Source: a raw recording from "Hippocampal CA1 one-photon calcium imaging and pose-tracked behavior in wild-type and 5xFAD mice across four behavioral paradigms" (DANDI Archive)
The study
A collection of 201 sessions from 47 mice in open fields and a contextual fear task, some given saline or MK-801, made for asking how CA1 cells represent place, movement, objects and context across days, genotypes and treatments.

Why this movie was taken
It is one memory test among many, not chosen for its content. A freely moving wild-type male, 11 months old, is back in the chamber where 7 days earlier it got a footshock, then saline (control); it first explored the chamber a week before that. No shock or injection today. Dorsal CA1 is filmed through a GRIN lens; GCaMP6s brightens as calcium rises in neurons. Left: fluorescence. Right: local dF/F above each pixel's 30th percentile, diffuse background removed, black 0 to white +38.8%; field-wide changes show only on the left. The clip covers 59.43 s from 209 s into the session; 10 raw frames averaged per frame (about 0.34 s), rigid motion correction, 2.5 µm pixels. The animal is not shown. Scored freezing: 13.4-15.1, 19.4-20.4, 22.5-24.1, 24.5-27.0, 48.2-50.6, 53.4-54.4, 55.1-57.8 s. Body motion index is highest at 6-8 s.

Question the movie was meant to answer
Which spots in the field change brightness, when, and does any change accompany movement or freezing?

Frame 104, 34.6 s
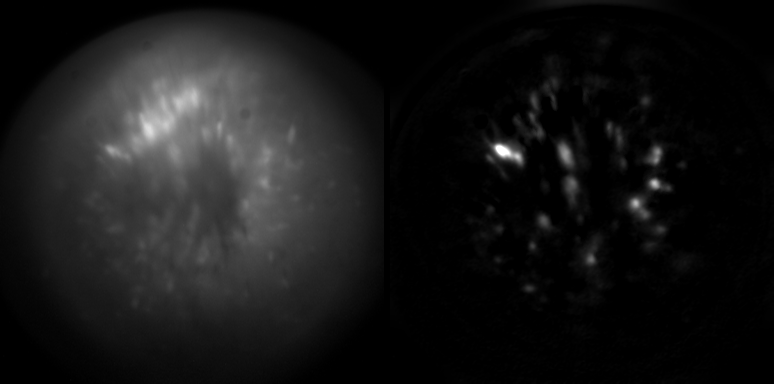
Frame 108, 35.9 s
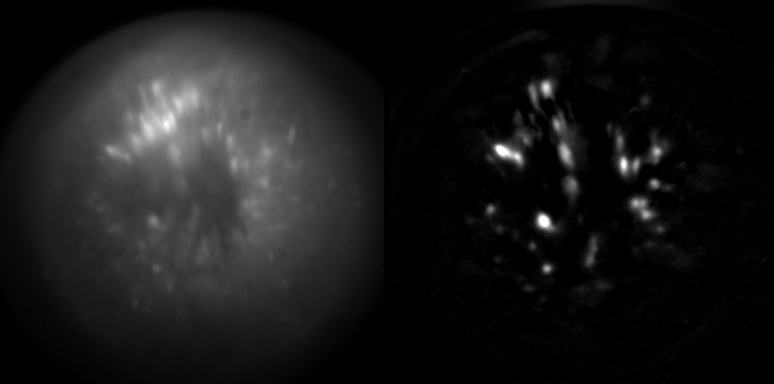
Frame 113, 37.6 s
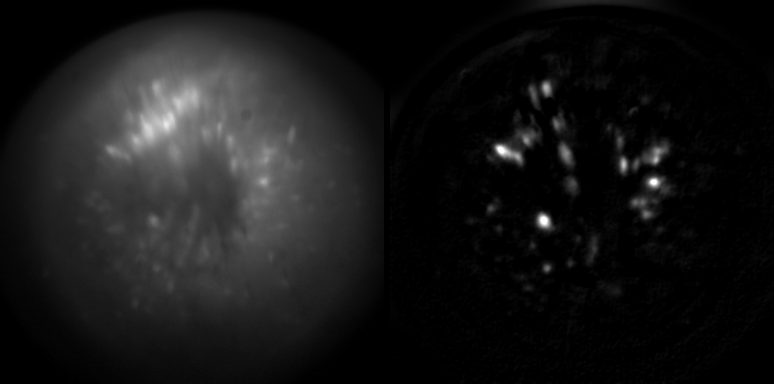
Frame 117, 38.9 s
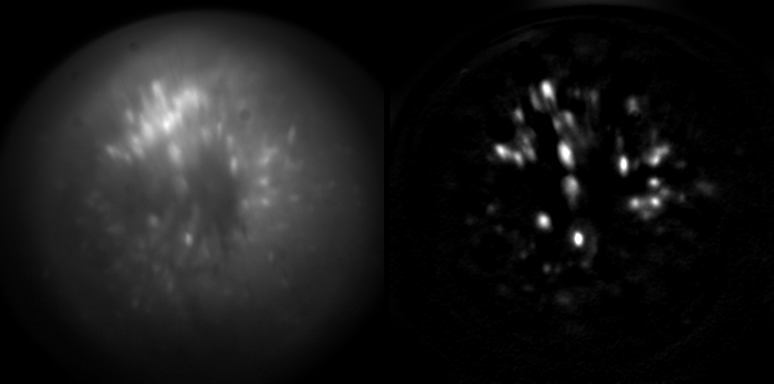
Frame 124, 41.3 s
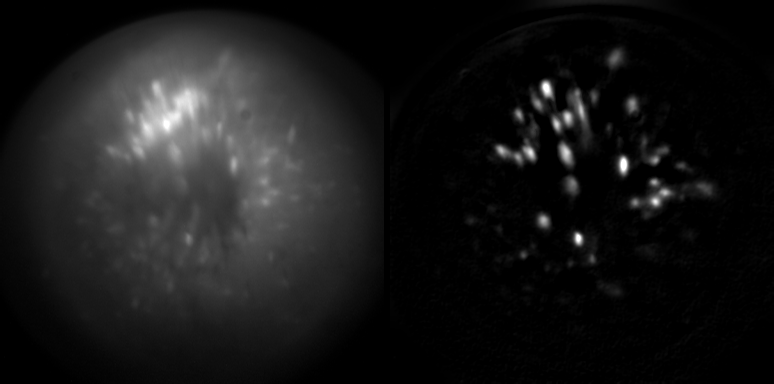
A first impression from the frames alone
Two joint activations of CA1, about 4 s apart, with a mostly different membership. Seen: at 34.2-34.9 s and 38.3-39.3 s many separated sources rise within about a second. The notes count about 20 of 115 each time, with 8 shared, which is more than chance alignment predicts. Afterwards sources part ways: some clear calcium at once, others climb for another second or refire. Known: CA1 ensembles can synchronise during locomotion outside ripples, and ripples belong mainly to sleep, immobility and consummatory behaviour. Inference: a shared movement-, place- or theta-linked input reaches a large pool and recruits a different subset each time, with a small common core. Synchrony on a one-second scale in a mobile mouse is not predicted by independent place cells. Part of it could come from focal change or from shared out-of-focus light.

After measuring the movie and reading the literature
Two brief group activations during vigorous movement
In one mouse back in a chamber where it was once shocked, 17 and then 19 of 106 visible memory-area cell signals rose together about four seconds apart, at times of vigorous movement, and the two groups shared only six members, a number that chance could give.

Two moments in this fear-test clip stand out. Near 34.9 s and 39.3 s, 17 and 19 of 106 separated CA1 sources begin to brighten together, where independently shifted sources reach 14 at most in 95% of trials. Moving each onset by only ±1 s destroys the peaks. The first reader saw this correctly. A third, broader rise at 3.7-5.0 s is not sharper than ±1 s jitter gives.

The claim that more cells are shared than chance predicts does not hold: 6 are shared and 3.7 expected (p=0.12), and the sizes of the rises are unrelated (r=0.03). The test is weak, with 37% power for doubled re-recruitment, so a modest common core could be missed. Many first-event cells were still bright, which also hides repeats.

Could the movie's making have produced it? Averaging ten frames blurs time to 0.34 s, so sub-second order is lost, but averaging cannot line up separate sources. The baseline is fixed per pixel and creates no onsets. Background subtraction does create false dimming beside rising cells: raw light falls in only 5 of 32 and 6 of 39 apparent dimmers, so I drop that argument. One-photon projection mixes depths, and field brightness rises about 10%, so weak members may be borrowed light. The 59-s excerpt limits every correlation. The tissue does not jump or stretch, though vessel contrast rises slightly at the first event. Focus is unlikely as the main cause, not excluded as a contributor.

Behaviour gives the best lead. Both events lie in the two most vigorous bins after 8 s. Onsets follow motion (rho 0.54; 0.41 without the event bins), and 8 of 10 events in the four positive movies lie at or above the 80th percentile of motion. Against it: two F30 events do not, the link outside event bins is significant in only one of three other positive movies, a mobile 5xFAD mouse shows no link, and motion-matched shuffles fall short of the largest peak in 4 of 4 positive movies. Either bouts shorter than 2 s or real network synchrony fills the gap. Frame-rate behaviour and LFP would decide, and are not available. Movement association is seen; cause is untested.

Joint activations repeat in 3 of 5 other movies, all fear tests; the two negatives are one mobile 5xFAD mouse and one nearly still open-field clip, so no claim about fear or genotype follows.

The nearest paper opened, PMC12923906, reports seconds-scale CA1 bursts with brief velocity increases in item-place learning. PMC11666460 finds slowing before bursts offline. What remains new is the setting and a null membership comparison: a new case of a known kind.

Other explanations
(1) Network synchrony beyond movement (theta- or ripple-linked). For: excess over the motion-matched null in 4 of 4 positive movies and over ±1 s jitter for the two events. Against: motion known only as 2-s means, so brief bouts inside a bin could give the same excess; no LFP; 0.34 s frames. About 30%. 
(2) Focus or brain motion as the main cause. For: events coincide with movement; vessel contrast borderline at event 1; slow field shift of 1-2 px. Against: no registration or expansion jump, no scaling with baseline, compact rises with fast onset and seconds-long decay, and the same measures do catch disturbances at 16.5 and 43.0 s. About 7%. 
(3) Shared out-of-focus light. For: field brightness rises about 10% at each event, non-members rise 6-8%. Against: local rises remain after background subtraction, in different places at the two events. About 3% as main cause; it may add weak members. 
(4) Reused core of cells, compatible with any of these: 6 shared against 3.7 expected; r=0.03; 31 shared against 25.4 pooled over six pairs in 4 movies. Not shown, not excluded (power 37% for a doubled weight). About 15%.

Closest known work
NEAREST: PMC12923906 (opened in passages; Sci Rep 2026): calcium imaging of CA1 in mice during item-place learning shows bursts of co-active cells, mostly no longer than a couple of seconds; activity correlates with speed, and bursts coincide with brief velocity increases relative to 5 s, but not 2.5 s, before or after. Same: seconds-scale CA1 bursts associated with movement. Left as new: only the setting (fear-memory test) and the comparison of membership between successive bursts, which was not in the passages read and here gives a null result. 
PMC11666460 (opened in passages; Nature 2024): miniscope CA1 bursts above shuffle, with the mouse slowing about 1 s before. Differs: offline periods, opposite movement sign. 
PMC12517686 (opened in passages; eLife 2025): voltage imaging, 25-ms theta-locked ensembles outside contralateral ripples in locomotion and immobility, about 40% of cells. Differs: much faster, novel context. 
PMC10641898 (opened in passages): wild-type CA1 desynchronises in locomotion, an opposite expectation. 
PMC12405281 (opened in passages): network-spike measures in 5xFAD fear conditioning, not aligned to movement in the passages read. 
PMC8775446 (opened in passages): CA1 population activity and place cells in free exploration, no bursts in the passages read. 
PMC13400744 (abstract only): motion-linked CA1 activity in immobility.

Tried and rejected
Excess sharing (10 shared, 4.4 expected, p=0.004) appeared with 204 loose sources that include rim pixels and split cells; p=0.12 after cleaning. Dimming of neighbours as evidence against an artefact: withdrawn, raw falls in only 5 of 32 and 6 of 39. Sharing between the 3.7-5.0 s event and the others: at chance. Registration jump, magnification change, multiplicative brightness: not found at the events. Vessel contrast: borderline at event 1, and partly contaminated by neuronal light.

